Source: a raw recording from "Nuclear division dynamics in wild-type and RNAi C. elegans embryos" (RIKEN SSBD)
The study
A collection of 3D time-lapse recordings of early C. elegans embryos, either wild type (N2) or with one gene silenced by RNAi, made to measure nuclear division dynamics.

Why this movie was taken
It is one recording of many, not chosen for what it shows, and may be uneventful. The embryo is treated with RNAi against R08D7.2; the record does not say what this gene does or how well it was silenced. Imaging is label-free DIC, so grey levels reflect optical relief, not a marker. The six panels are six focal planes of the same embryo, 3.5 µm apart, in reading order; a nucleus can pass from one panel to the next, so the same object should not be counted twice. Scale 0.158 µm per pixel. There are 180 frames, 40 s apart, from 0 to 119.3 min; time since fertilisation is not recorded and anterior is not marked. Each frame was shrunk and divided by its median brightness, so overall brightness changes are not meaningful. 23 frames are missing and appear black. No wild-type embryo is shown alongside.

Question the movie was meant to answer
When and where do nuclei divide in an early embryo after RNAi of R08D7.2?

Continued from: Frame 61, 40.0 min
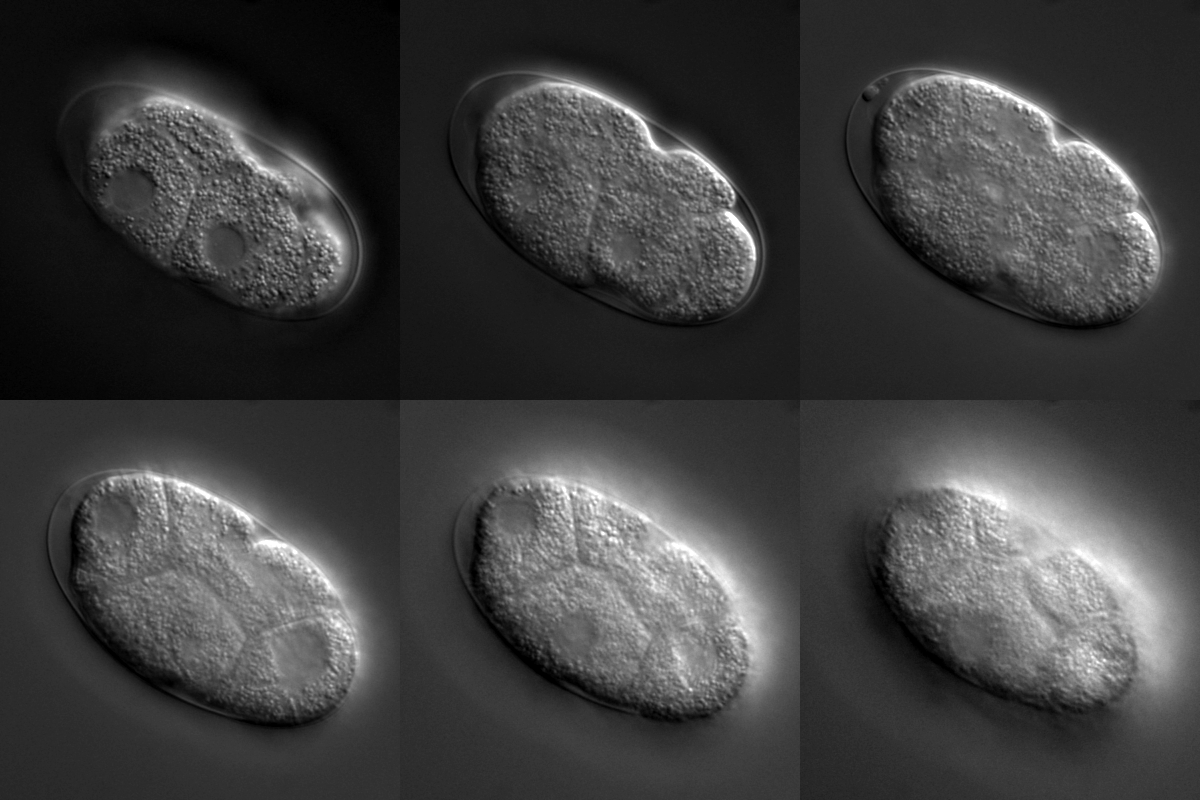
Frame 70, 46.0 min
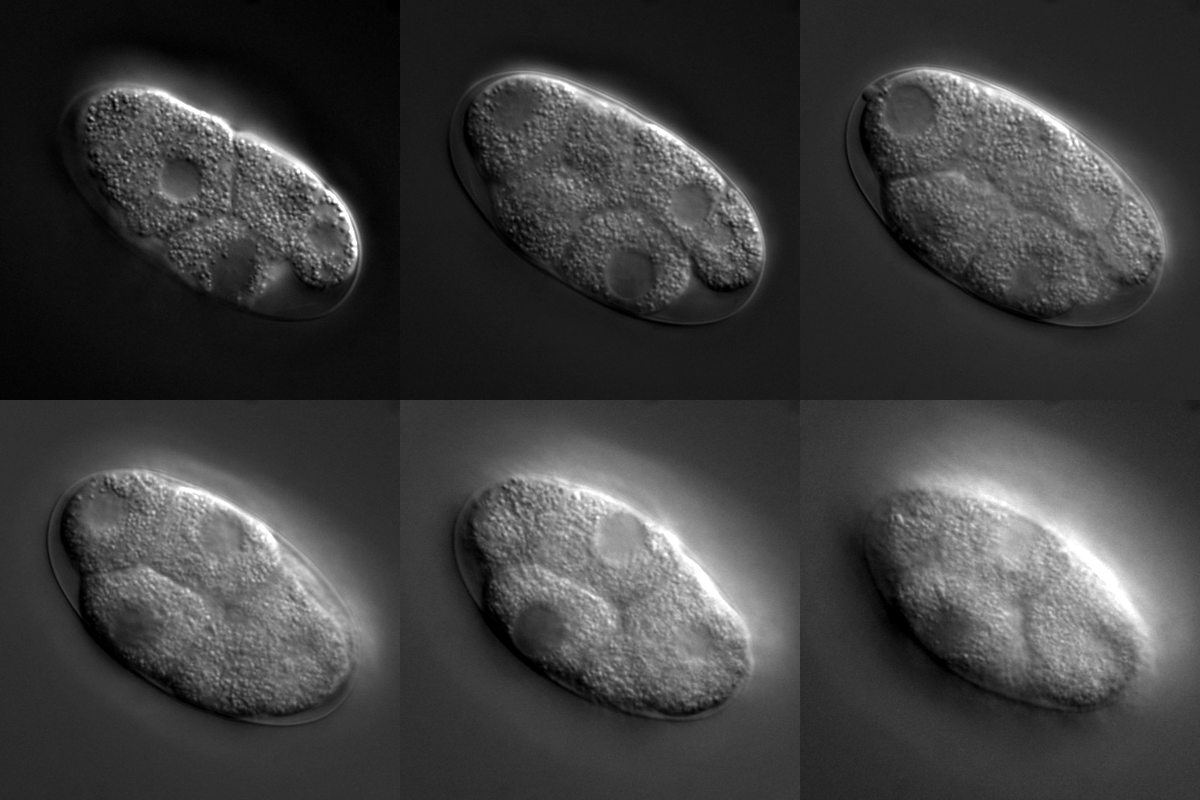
The embryo has probably reached the eight-cell stage: EMS has finished dividing and P2 has followed. The EMS furrow closes by 41.3-42.0 min, and E rounds up beside the posterior cell. P2's clear zone, round at 40.0 min, narrows and lengthens by 41.3 and is a spindle-like strip by 42.7, placing envelope breakdown roughly 3-4 min after EMS's. P2's furrow was unseen, but by 46.0 min a small cell with its own nucleus, probably P3, occupies the posterior tip. C is probably the deeper neighbour, though its nucleus is faint. Germline precursors are typically the smaller daughters.

The cells also changed places together between 42.7 and 46.0 min, best explained by a roll of the whole embryo around its long axis, not by individual migration. Probable MS and E now lie in the shallow planes, so the ventral side likely turned toward them. Spindle elongation inside the shell could contribute. Four large intact nuclei fit the AB granddaughters in interphase; none has visibly entered mitosis.

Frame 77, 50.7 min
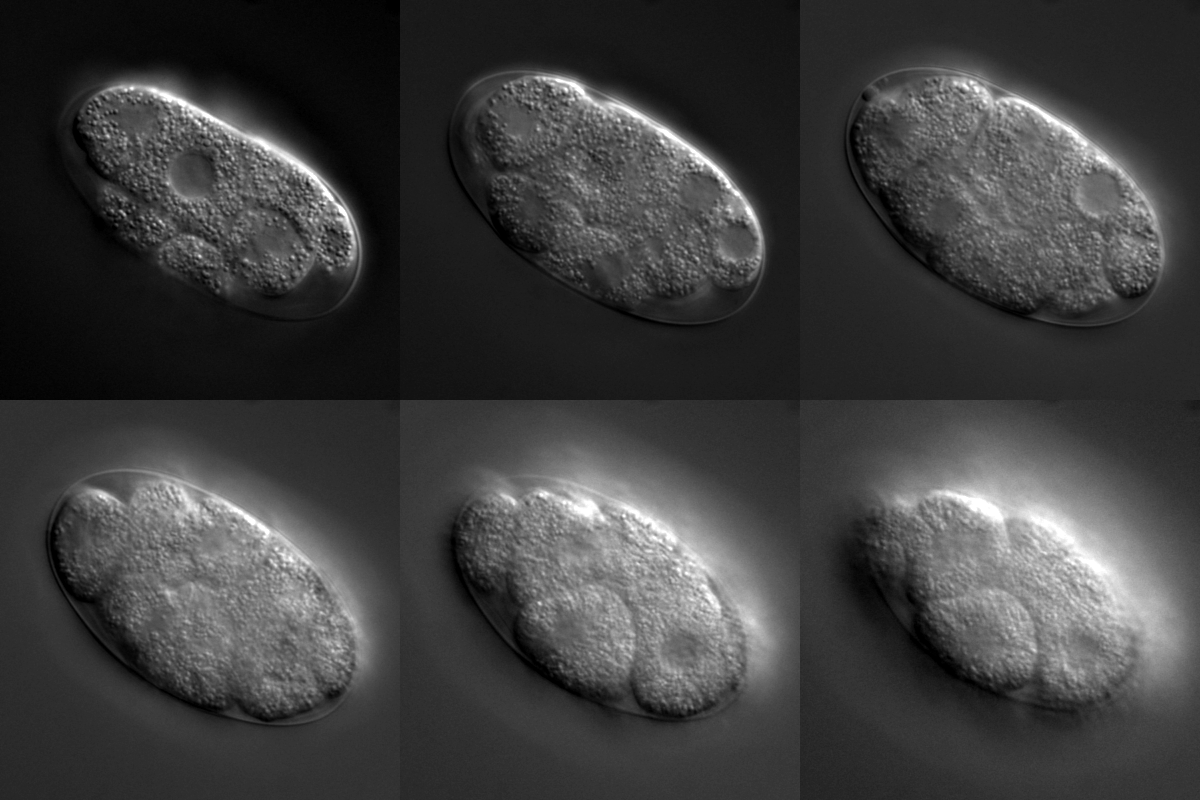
The four AB granddaughters have entered mitosis almost together, taking the embryo from eight cells toward twelve, while the other lineages stay in interphase. Their nuclei are still evident at 47.3 min. The two along the upper flank fade by 48.0, and all four have lost their rounded outlines by 49.3. Envelope breakdown thus follows that of ABa and ABp by about 14 min, so the AB clock keeps its earlier pace with no obvious slowing.

A narrow clear zone in the cell beside MS at 49.3-50.0 min is probably its spindle. Clefts then indent the anterior and upper flank from 50.0 min, and by 50.7 rounded cells and small granule-poor areas suggest cytokinesis and early nuclear re-formation. The large deep anterior cell has rounded up, but I cannot confirm that it has divided.

MS, E and P3 keep intact nuclei, and a nucleus becomes distinct in the deep posterior cell, strengthening its identification as C. The AB-first order is preserved.

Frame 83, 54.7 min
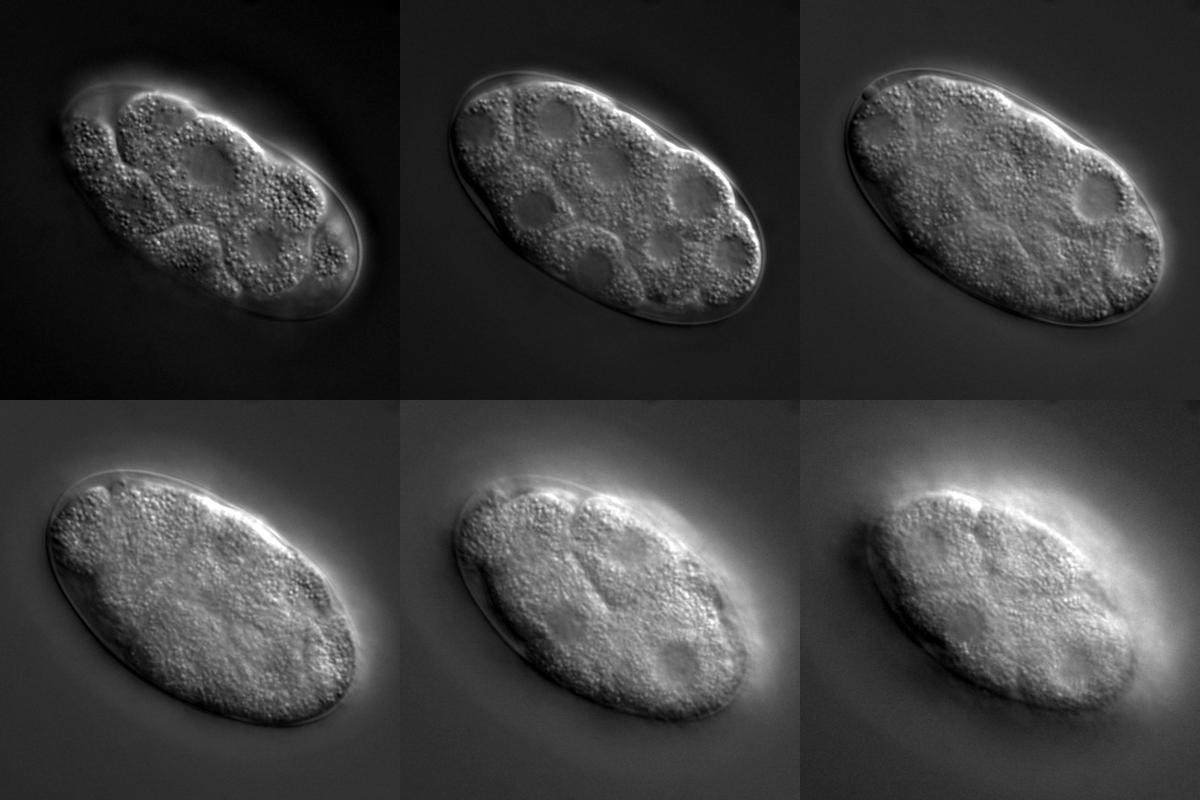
The embryo has reached the twelve-cell stage: all four AB granddaughters have divided, and their eight daughters are back in interphase. New nuclei become recognisable from about 51.3-52.0 min and are mostly distinct by 53.3, as their re-formed envelopes exclude granules and probably swell by nuclear import. Following nuclei through the planes at 54.7 min gives eight AB nuclei plus MS, E, C and P3. The large deep anterior cell, whose division I left open, gains a nucleus by 52.0 min and then flattens against its neighbours, so it was most likely a newly born daughter still rounded from mitosis.

Cells also rearrange as mitotic rounding relaxes. An AB daughter pushes into the shallow anterior gap from 53.3 min, while E bulges beside P3 and a groove sharpens between them.

MS's nucleus softens in the first plane as it becomes clearer in the second, probably by moving deeper; early prophase cannot be excluded. MS, E, C and P3 have not visibly broken down, so the AB-first order holds.

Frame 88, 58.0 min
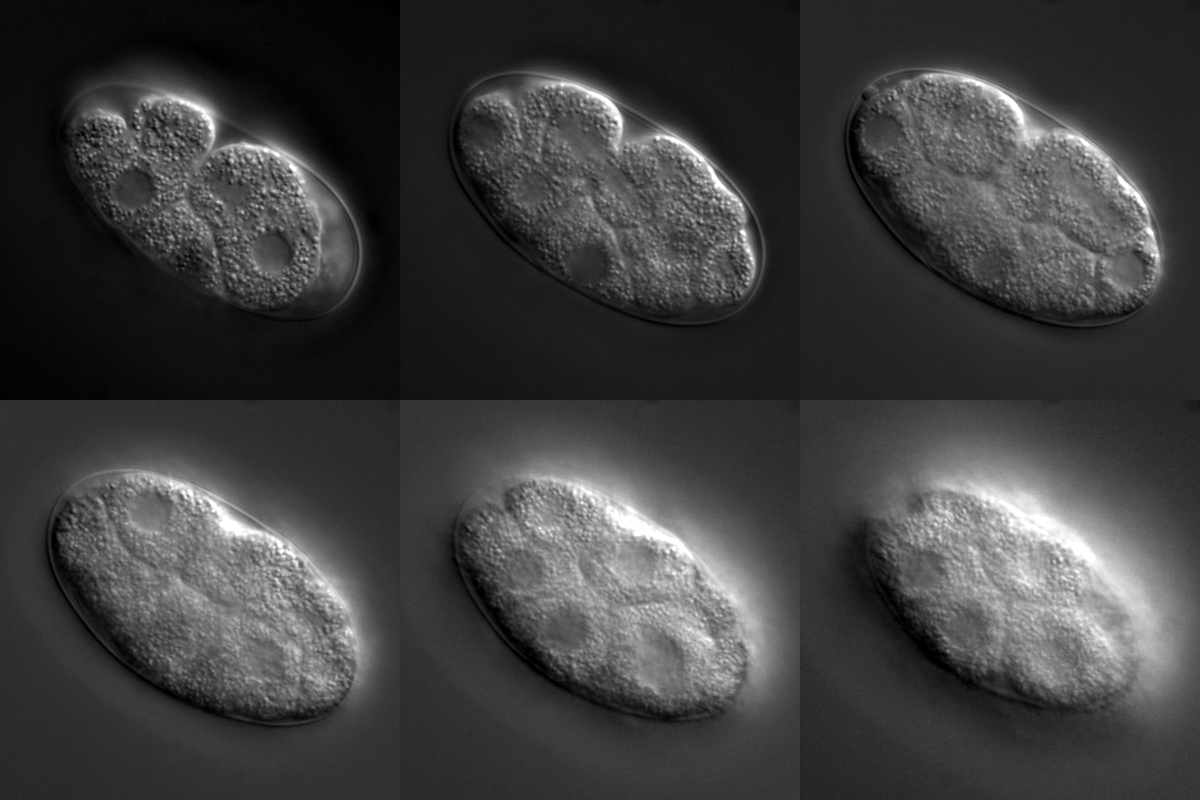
MS has divided and E has probably entered mitosis, while the AB descendants, C and P3 remain in interphase. MS's nucleus is still recognisable at 55.3 min but gone by 56.7, about 18 min after EMS's breakdown and 7 min after that of the AB granddaughters. A notch forms over the former MS nucleus at 57.3 and becomes a deep cleft by 58.0. It most likely separates MSa from MSp along the long axis, although complete closure is not certain.

E's round nucleus also fades by 56.7 min, leaving a diffuse granule-poor zone. That fits envelope breakdown and spindle assembly, but I see no clear E furrow. In wild type, MS and E likewise divide after the AB granddaughters, MS slightly first.

An AB nucleus anterior to MS sinks from the second plane to the fourth, probably displaced by the elongating MS. P3 withdraws from the shallowest plane. All eight AB nuclei can be followed, so no AB descendant has re-entered mitosis.

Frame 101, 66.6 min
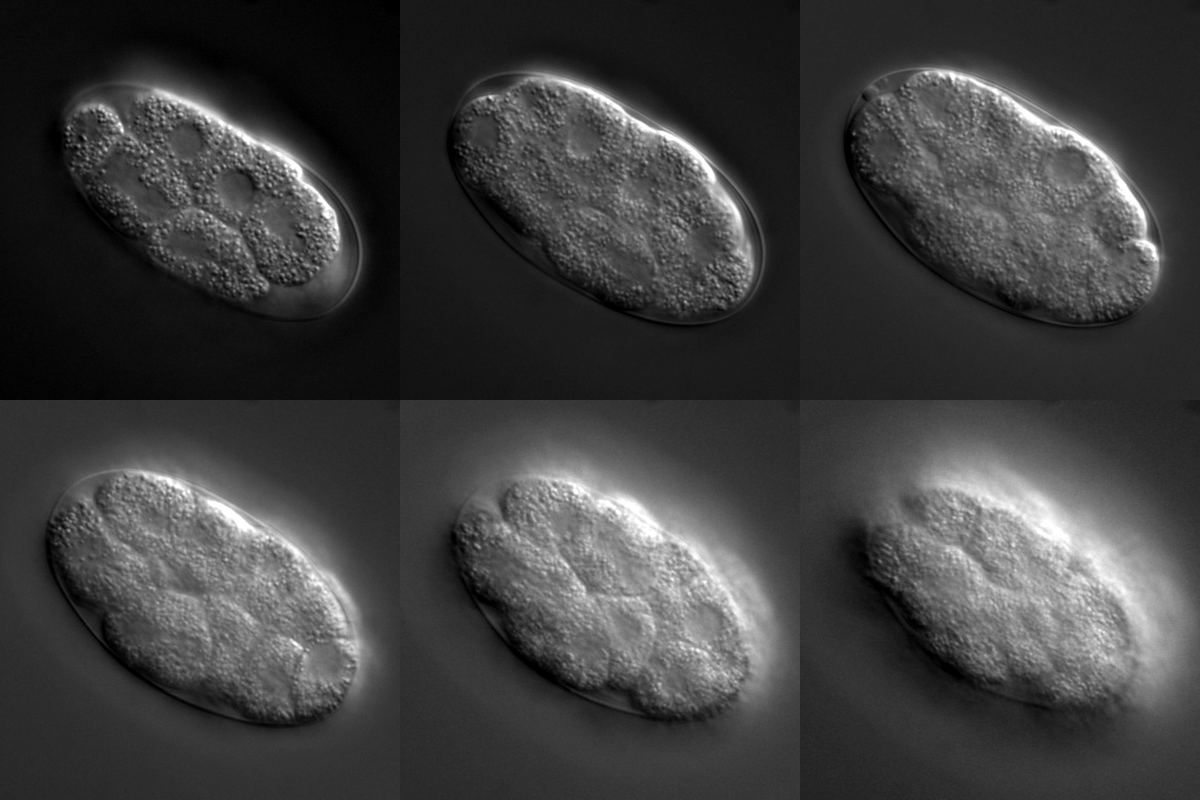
E, MS and C have all finished dividing, and the eight AB descendants have now entered their next mitosis, so the embryo is passing from about 15 cells toward 24. E completes its furrow by 59.3 min, when clefts divide the ventral flank into MS and E daughters. Small blebs at the posterior surface then fade, probably reflecting contractile cortex during or just after cytokinesis.

C's nucleus is still clear at 59.3 min. By 62.6 a deep notch marks C's flank, so C divided largely unseen, after MS and E as in wild type.

The shallow AB nuclei grow large and remain round at 64.0-65.3 min, then become diffuse, elongated clear zones by 66.6, consistent with envelope breakdown and spindle assembly. Deeper AB nuclei fade too, less clearly. This round follows the last by about 17 min rather than 14. AB cycles also lengthen in wild type, so this is not evidence of an RNAi delay.

Probable MS and E daughter nuclei remain round, and P3's nucleus is intact, so P3 is still the last of its cohort.

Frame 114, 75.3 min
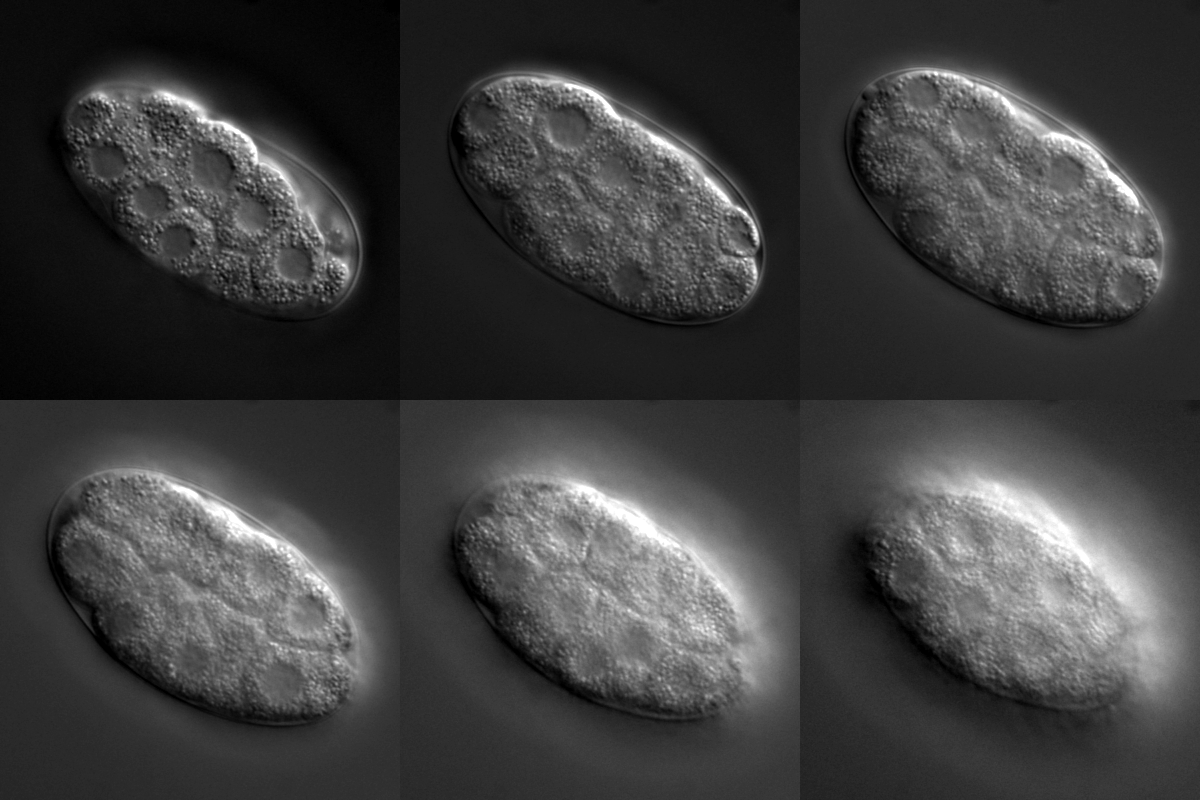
The AB lineage has completed another division, from eight to probably sixteen descendants, taking the embryo to about the 24-cell stage. The diffuse mitotic zones of the shallow AB cells give way to furrows by 68.0 min. Small granule-free nuclei appear from 69.3-70.6 and are sharply rounded by 72.6, so these cells move from spindle to interphase in about 6 min. Deep nuclei are too faint for a complete count.

P3 has divided too, last of its cohort. Its nucleus, still round at 66.6 min, becomes an elongated clear zone by 68.0-68.7, and a furrow cuts through that zone at 69.3. By 70.0 a cleft separates a smaller daughter beside the E cells from a larger one at the posterior tip, and nuclei re-form in both. Their places fit the germline founder P4 and its somatic sister D, since in wild type P4 is born next to E.

Several large nuclei, probably of MS and E daughters, stay intact throughout, fitting their longer cycles. In wild type the E daughters ingress near this stage; I see no clear inward movement yet.

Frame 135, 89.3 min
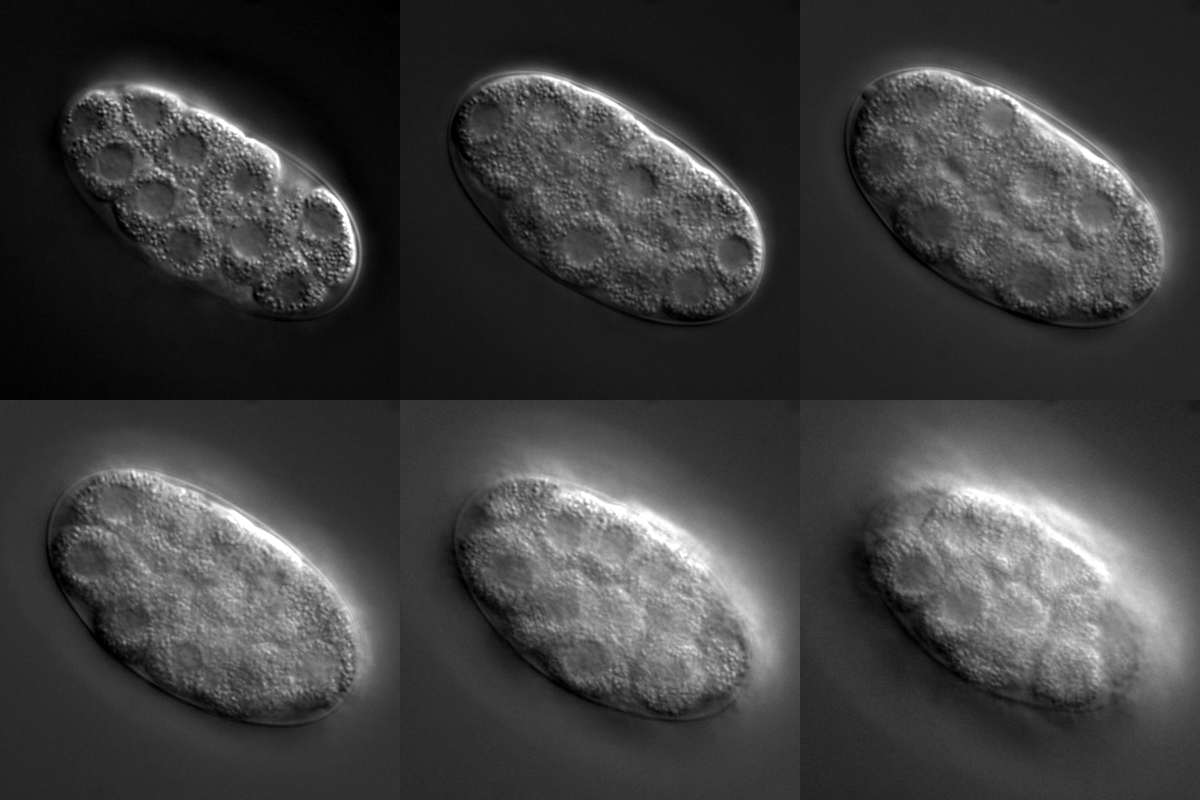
The MS lineage has divided again, while shallow AB descendants stay in interphase. Two large nuclei along the probable ventral flank, presumed MSa and MSp, remain at 75.3-77.3 min. By 80.0 they lose their outlines as this flank bulges and clefts, consistent with mitosis about 23 min after MS. Smaller nuclei fill out there by 86.6-89.3. Among deep posterior cells, large nuclei at 82.6 give way to diffuse clear zones by 86.6, then several rounder nuclei and a new cleft by 89.3. These are probably C's daughters dividing, after MS's as in wild type.

Shallow AB nuclei persist throughout, more than 20 min after their last mitosis; cycles lengthen normally here, so this does not establish a delay.

The smaller P3 daughter, probably P4, rises into the shallowest plane and spreads into the gap. The presumed Ea nucleus moves about 4 µm inward by 89.3 min as the flank smooths, while Ep's hardly sinks. This is perhaps early gastrulation, which in wild type uses apical actomyosin constriction. I cannot confirm that its cell has left the surface.

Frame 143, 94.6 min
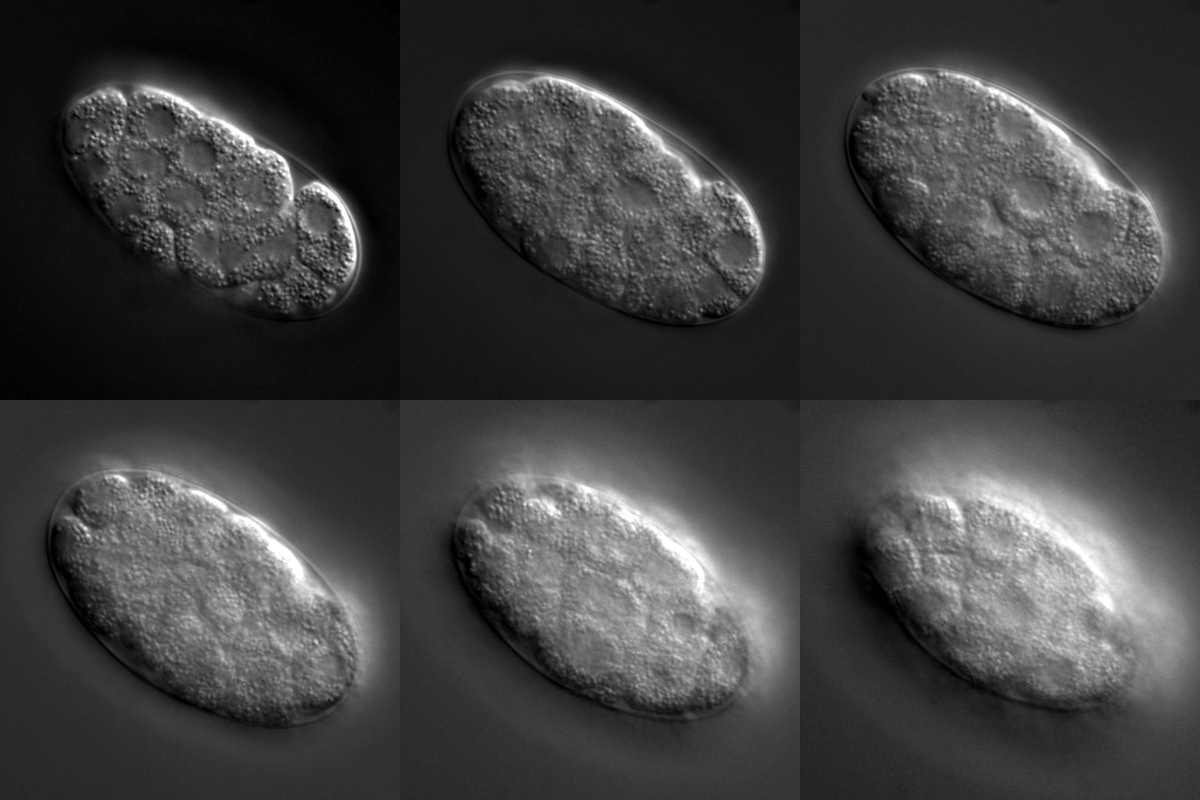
The AB descendants have entered another roughly synchronous mitosis, while several other lineages stay in interphase. The deeper nuclei are still round at 90.0 min but largely lose their outlines by 92.0, and many along the flank opposite the MS descendants follow by 94.0, consistent with envelope breakdown. One shallow nucleus near the posterior cells lengthens, leaving two clear areas in its place by 94.6, probably anaphase or re-forming daughters. Deep anterior cells round up with sharp clefts between them, as expected when cortical tension rises for cytokinesis; I cannot count completed divisions.

This round follows the last by about 25 min, against 17 before. AB cycles also lengthen in wild type as CDC-25 activity falls, so an RNAi delay is not shown.

Two large interior nuclei, probably Ea and Ep, remain intact beneath the ventral flank, fitting their prolonged cycle during gastrulation. Ep's now also sinks, by about 3 µm, which strengthens the case for ingression, although covering by neighbours is not clear. Most presumed MS nuclei and the nuclei of both P3 daughters also persist. The cleft in front of the small posterior cell deepens, probably as neighbours round or pull inward.

